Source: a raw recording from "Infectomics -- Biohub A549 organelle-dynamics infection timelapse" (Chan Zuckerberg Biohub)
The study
The archive collects 3D time-lapse recordings of live human lung adenocarcinoma A549 cells carrying fluorescent reporters, with and without flavivirus, on the Mantis label-free and light-sheet microscope. For this marker there are 16 Zika virus fields (MOI 5, well B4) and 4 uninfected fields (well A4). Fields of one well can overlap and are not independent replicates.

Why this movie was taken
It is one Zika virus field from that collection, not chosen for what it shows. Left panel: light-sheet fluorescence; green is G3BP1, a cytosolic protein that gathers in stress granules; magenta is pAL17, a viral infection reporter. From general knowledge, not the record, such sensors are anchored in the endoplasmic reticulum and enter the nucleus once cut by the viral protease. Right panel: label-free phase of the same field, one plane. There are 67 frames, 30 min apart, from 3 to 36 h after infection (taking the archive's 'hours post perturbation' as the first frame); 0.227 µm per pixel. Fluorescence is a projection that may not span the whole cell depth, at gamma 0.7 and fixed contrast; the brightest parts can saturate. Bleaching, drift and focus are uncorrected.

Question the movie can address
Do the distributions of G3BP1 and the reporter, and the cells' appearance, change over time after virus addition, and if so when and in which cells?

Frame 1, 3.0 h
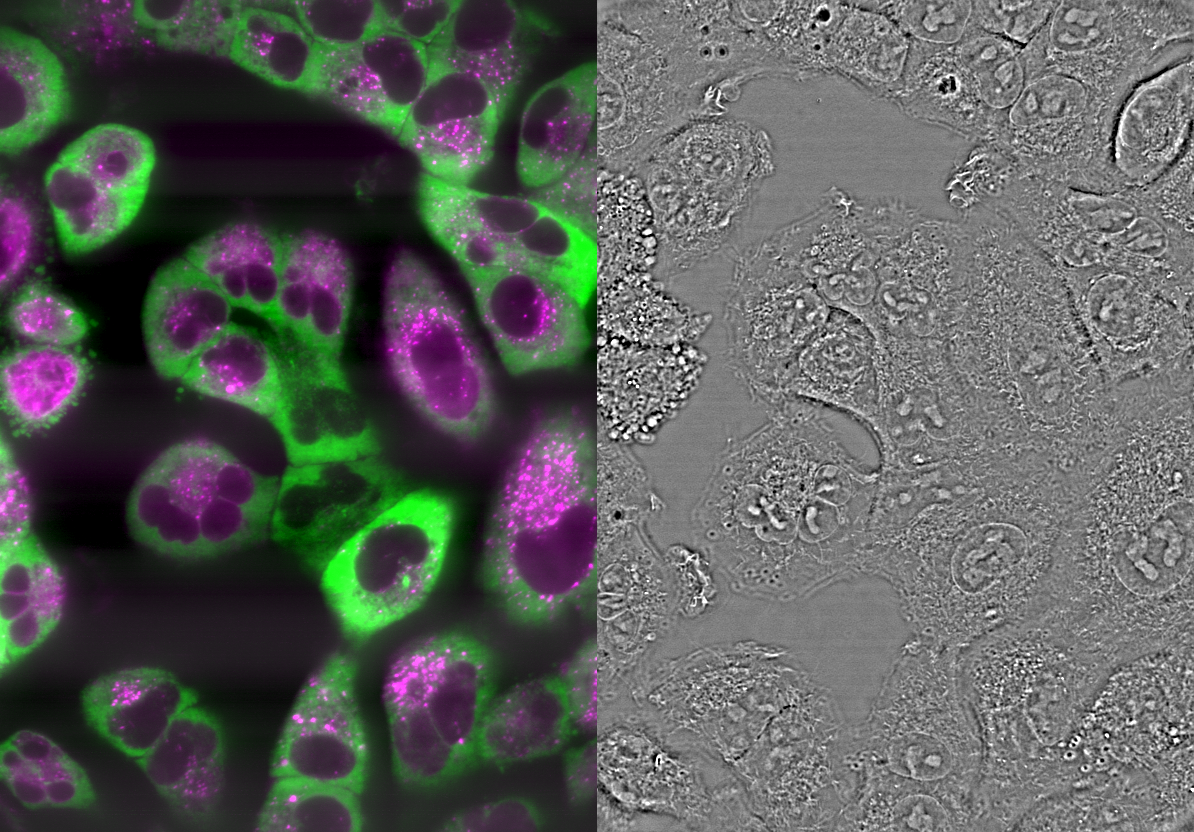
The A549 cells are epithelial-like lung carcinoma cells, here carrying two readouts of how they meet Zika virus. G3BP1 is an RNA-binding protein normally dispersed through the cytosol; when translation stalls and untranslated mRNA accumulates, it condenses with that mRNA into stress granules. Flaviviruses translate and replicate at the ER, and other work shows that they can blunt this response. If pAL17 works as such sensors generally do, viral protease would cut it from the ER and send it into the nucleus, so nuclear gain would report viral protein production, hours after entry.

At 3 h the cells look largely pre-response. G3BP1 is smooth in the cytoplasm and excluded from nuclei, at levels that differ widely between cells; the brightest central cell has one compact juxtanuclear spot, too little to call a stress granule response. The reporter lies mostly in perinuclear puncta, possibly lysosomes or aggregates, above a dim haze. Most nuclei hold little of it, though the elongated cell's nucleus starts somewhat higher, and two central cells show almost none, so they may be unable to report infection. Many cells have lobed or multiple nuclei. Most are spread with clear nucleoli, but a rounded, coarsely granular cluster at the gap's edge already looks unhealthy, probably too early to blame on Zika replication.

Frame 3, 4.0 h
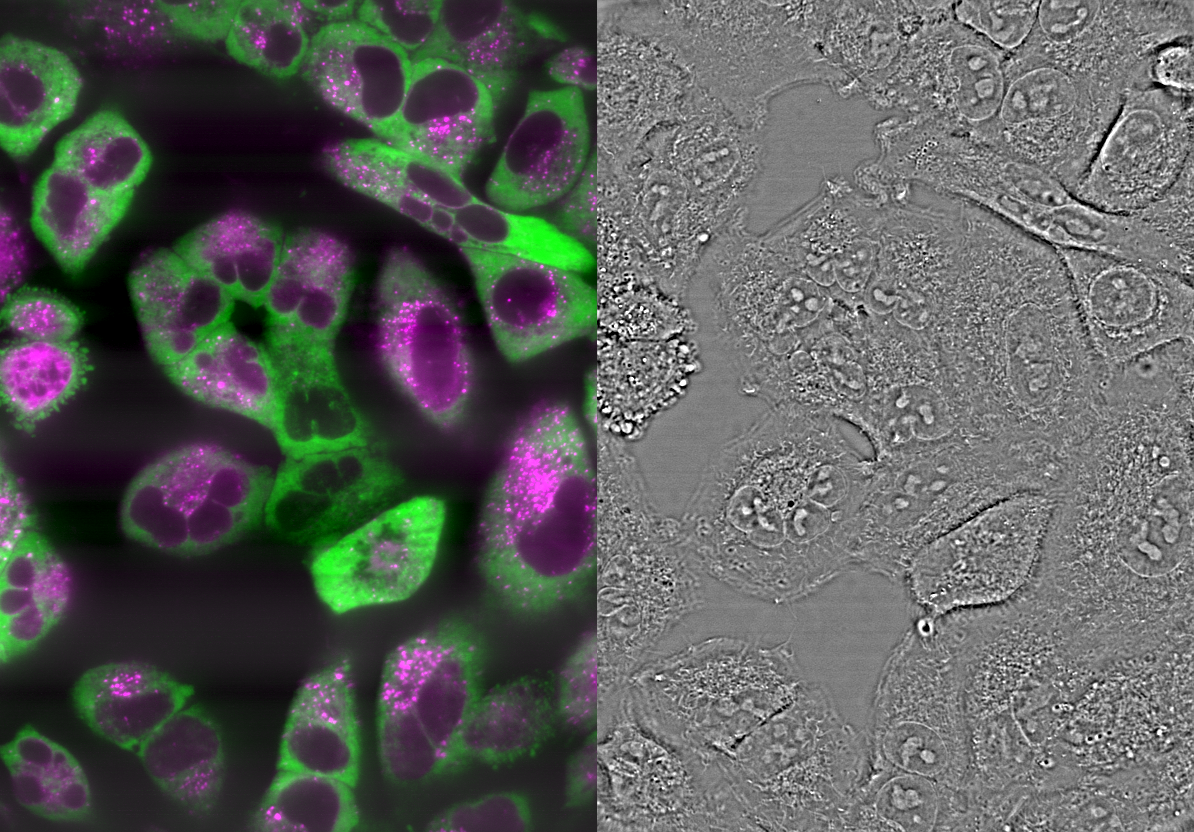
The brightest G3BP1 cell enters mitosis, the clearest event of this hour. At 3.5 h it was still flat, with a G3BP1-free nucleus and visible nucleoli. By 4 h the nuclear border and nucleoli are gone, G3BP1 has spread into the former nuclear area, and the cell has pulled in its edges and become more refractile. The nuclear envelope has therefore broken down; the remaining dark patches are probably condensed chromosomes excluding G3BP1. Reporter in the middle of this cell shows mixing or ER rearrangement, not protease cleavage, so the cell should be judged only after its nuclei re-form.

The multinucleate cell at the upper edge of the gap stretches and pushes into the open space, as motile A549 cells do. Elsewhere G3BP1 stays diffuse, reporter puncta remain perinuclear, and no nucleus clearly gains reporter, so neither a stress granule response nor protease activity is detectable yet. The granular cluster keeps blebbing.

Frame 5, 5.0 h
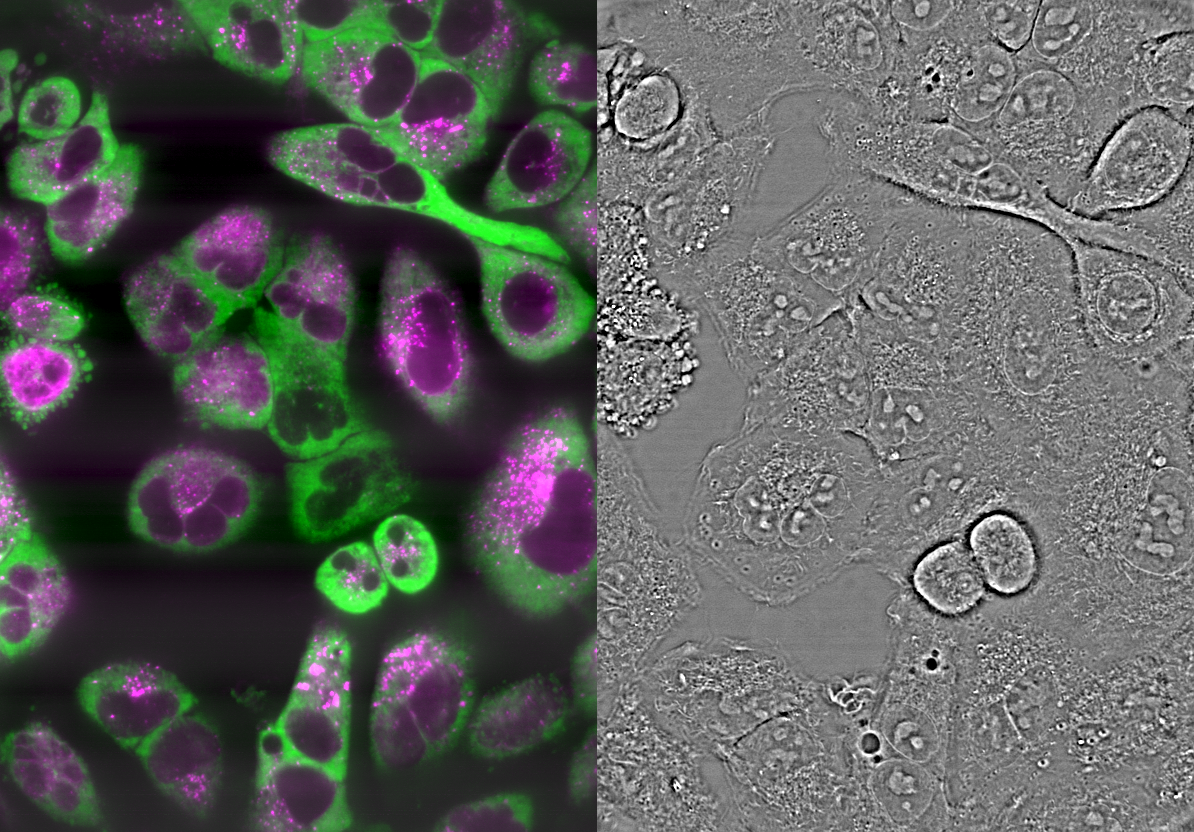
The brightest G3BP1 cell completes mitosis: by 4.5 h it had rounded up around a straight G3BP1-free bar, the metaphase chromosome plate, and by 5 h a cleavage furrow has split it into two rounded daughters. Dark patches in each are probably separated chromatin or re-forming nuclei, confirming the earlier reading of envelope breakdown. Both daughters inherit reporter puncta, and G3BP1 stays without granules, so at least this cell can pass through division 5 h after virus addition. Debris by its old attachment point is probably membrane left behind as it rounded.

A second cell, at the upper-left edge, rounds up and then appears to divide, although its partner is cut off.

The multinucleate migrating cell advances into the gap while its rear, rich in smooth G3BP1, thins into a tail. In one blebbing cell of the sick cluster the reporter brightens and looks more filled-in, but shrinkage or dying could explain this. No healthy interphase nucleus clearly gains reporter.

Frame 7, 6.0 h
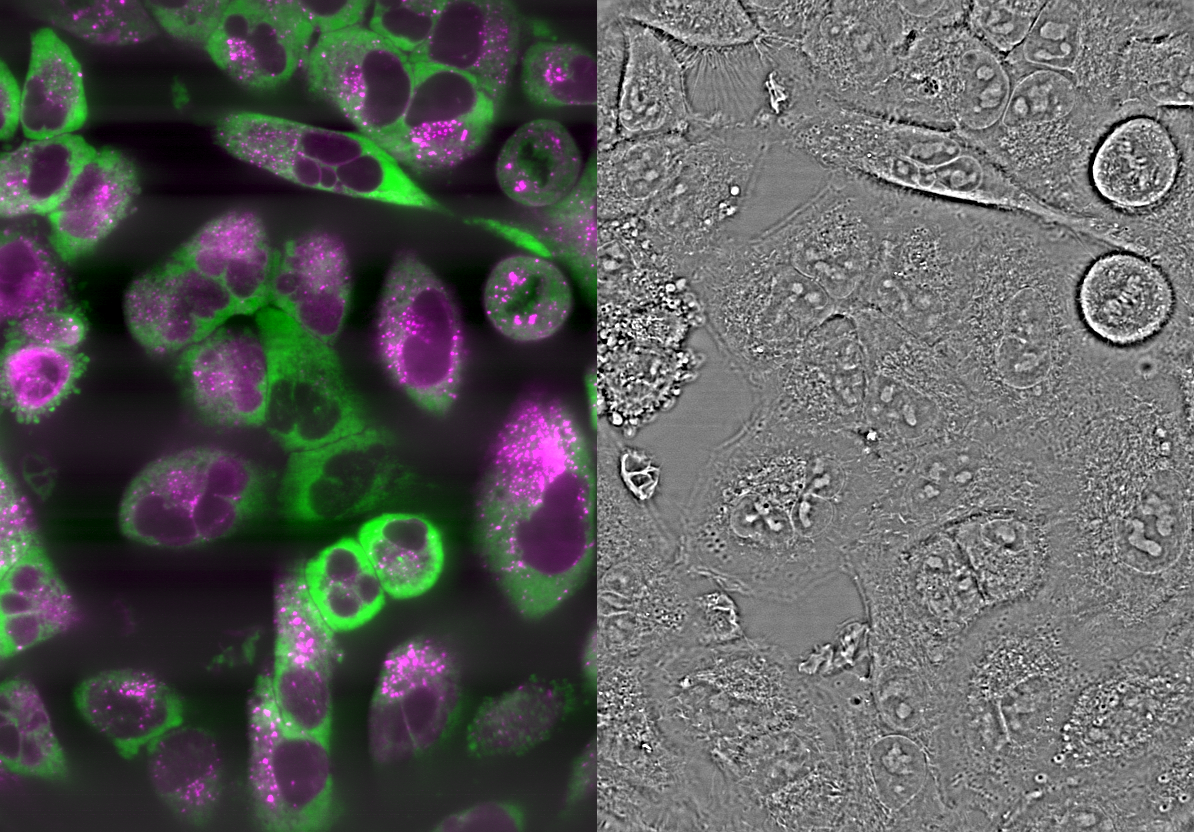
Two neighbouring cells along the right edge enter mitosis, showing that division continues 6 h after virus addition. Both still had nuclei at 5 h. By 5.5 h the lower one has lost its nuclear border, and by 6 h both are round and refractile, with G3BP1 filling the cell except for a central chromosome patch. Their reporter puncta gather around the chromosomes, probably vesicles or aggregates displaced by the spindle, so this is not protease cleavage.

The G3BP1-bright daughters leave mitosis: they flatten and their G3BP1-free nuclei enlarge. One daughter has several separate nuclear compartments, so imperfect chromosome packaging may help explain the multinucleate cells here. Their new nuclei remain low in reporter, as do other healthy nuclei, and G3BP1 stays diffuse.

The migrating cell's tail narrows until its G3BP1 signal is interrupted, consistent with rear retraction. Similar debris now appears at several sites, weakening my earlier reading of it as membrane left by the rounding cell.

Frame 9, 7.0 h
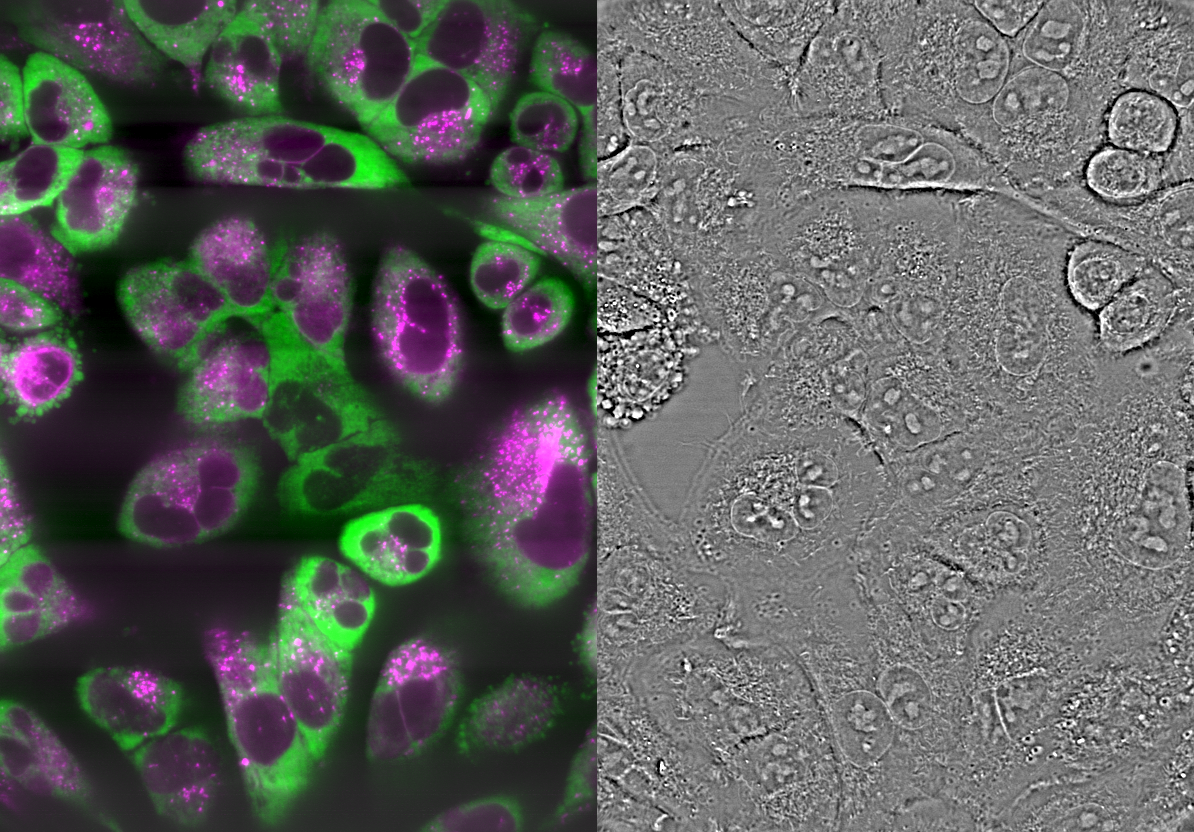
Both mitotic cells at the right edge complete division. By 6.5 h each has cleaved in two. By 7 h the daughters are less round and G3BP1 is again excluded from clear, re-formed nuclei. The upper pair looks unequal and blebbing at 6.5 h but evens out by 7 h, probably transient cortical instability around cytokinesis rather than death. Reporter puncta pass to both daughters of each pair and stay beside or over the new nuclei, which do not fill with reporter.

The G3BP1-bright daughters separate and spread, and both now show several nuclear compartments, which strengthens the idea that division here often leaves fragmented or lobed nuclei. In the elongated cell, reporter sharpens along the nuclear rim and a groove, probably ER or vesicles packed against a folded envelope, not cleaved reporter inside.

Cells close most of the open gaps, while the migrating cell shortens but keeps a thin tail, so its rear has thinned without clearly detaching. G3BP1 remains diffuse.

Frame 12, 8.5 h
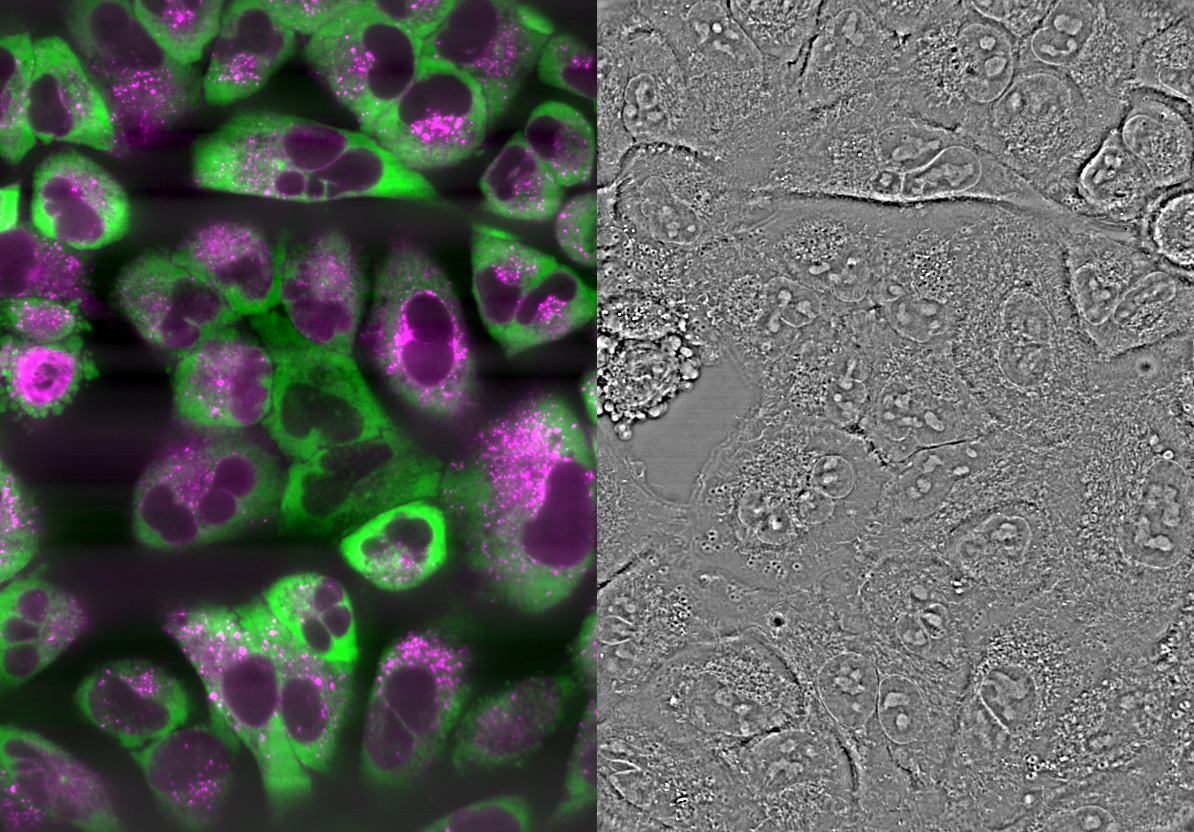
The cells keep re-spreading after division, with no clear sign yet of a stress granule response or viral protease activity. Both daughter pairs at the right edge flatten around nuclei that exclude G3BP1. The lower pair now lies within one outline with no obvious boundary, so its furrow may have regressed to give a binucleate cell, although tight contact could look the same. Another cell at that edge pulls in its spread body and rounds up, perhaps approaching mitosis.

One cell in the central cluster briefly blebs: at 8 h G3BP1-filled bulges ring its margin and the nuclear outline blurs, but by 8.5 h it is smooth again. Recovery within 30 min suggests a transient contraction of the cortex rather than death, and bulges at the edge are not stress granules.

The elongated cell's nucleus now looks clearly two-lobed, with reporter packed around its waist but not filling either lobe, supporting the folded-envelope reading. The sick cluster still blebs, with reporter remaining bright in the same cell.

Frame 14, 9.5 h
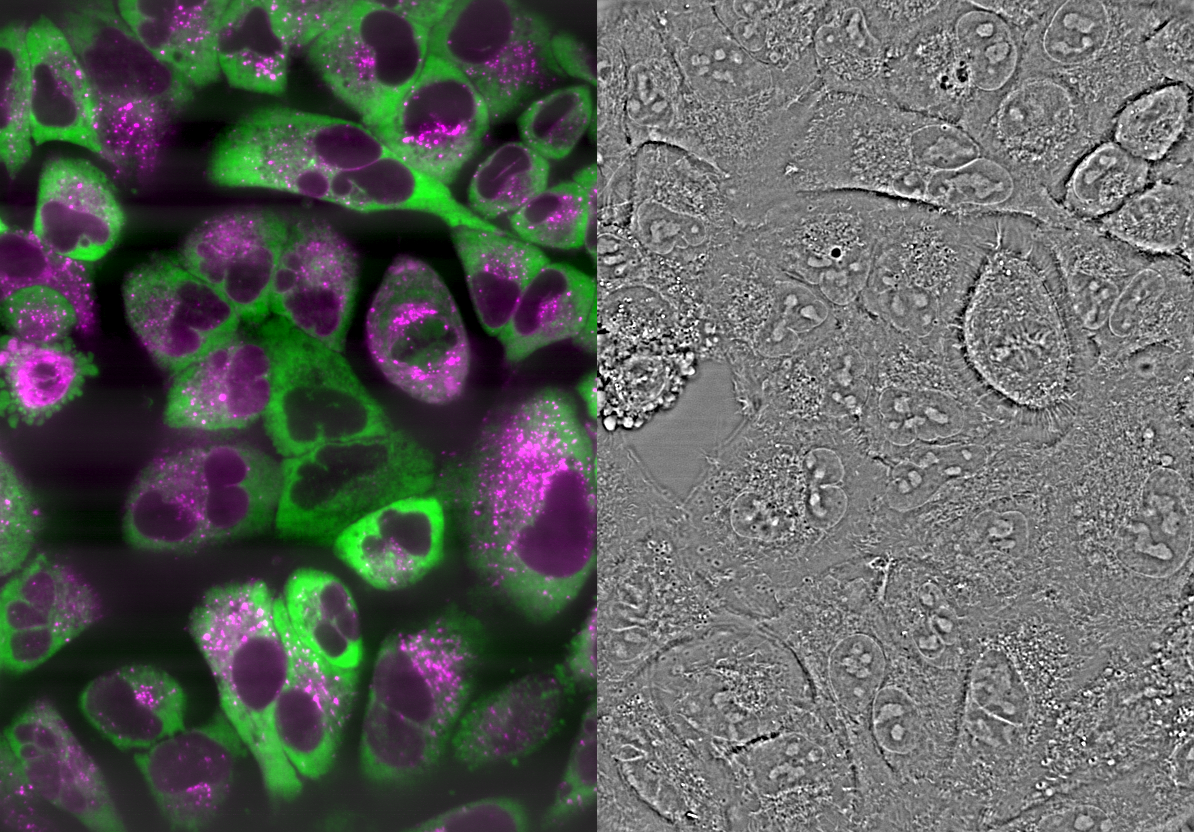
The elongated cell with the two-lobed nucleus enters mitosis, so cells are still starting division 9.5 h after virus addition. At 9 h both lobes still excluded G3BP1. By 9.5 h the nuclear border is gone, G3BP1 has entered the central area, and condensed chromosomes form a spiky central array, which fits prometaphase. The cell has pulled in its body, leaving fine retraction fibres that mark its former attachments. The reporter that packed the nuclear waist and rim now lies as puncta on opposite sides of the chromosomes, probably membranes displaced by the spindle. Its dispersal with the envelope supports the earlier view that this reporter sat outside the nucleus.

The rounded cell at the right edge flattens again around a G3BP1-free nucleus. It may have divided, but no full division is visible and a partner could lie outside the field.

Other interphase nuclei gain no clear reporter and G3BP1 remains diffuse, so neither infection readout has changed. The sick cluster keeps blebbing.

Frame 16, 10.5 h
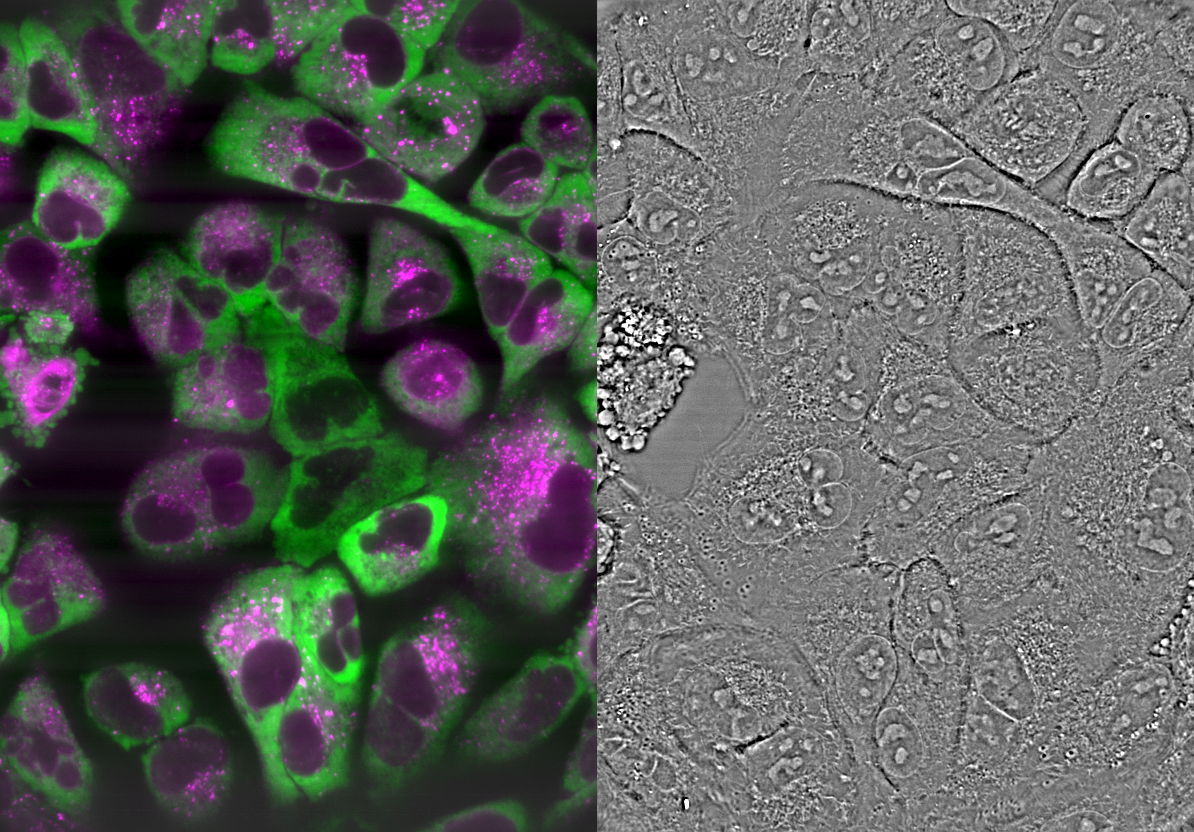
The elongated cell completes mitosis. By 10 h a furrow has pinched it into two rounded, refractile daughters, and by 10.5 h both have flattened around re-formed nuclei that exclude G3BP1. The lower daughter's nucleus looks more evenly filled with reporter than its sister's or most neighbours'. This could be an early sign of protease cleavage, but reporter-bearing membrane over a small new nucleus, or soluble reporter enclosed as the envelope closed, could look the same. The mother also started somewhat high, so only a sustained rise as the nucleus expands would count.

The cell above the migrating cell's tail enters mitosis: reporter puncta ring its nucleus at 10 h, then scatter by 10.5 h as the envelope breaks down, G3BP1 enters and condensed chromosomes appear. One recent daughter at the right edge rounds up at 10 h and relaxes again, probably a transient contraction.

G3BP1 stays diffuse in healthy cells. The sick cluster becomes more compact and granular, consistent with progressive death.

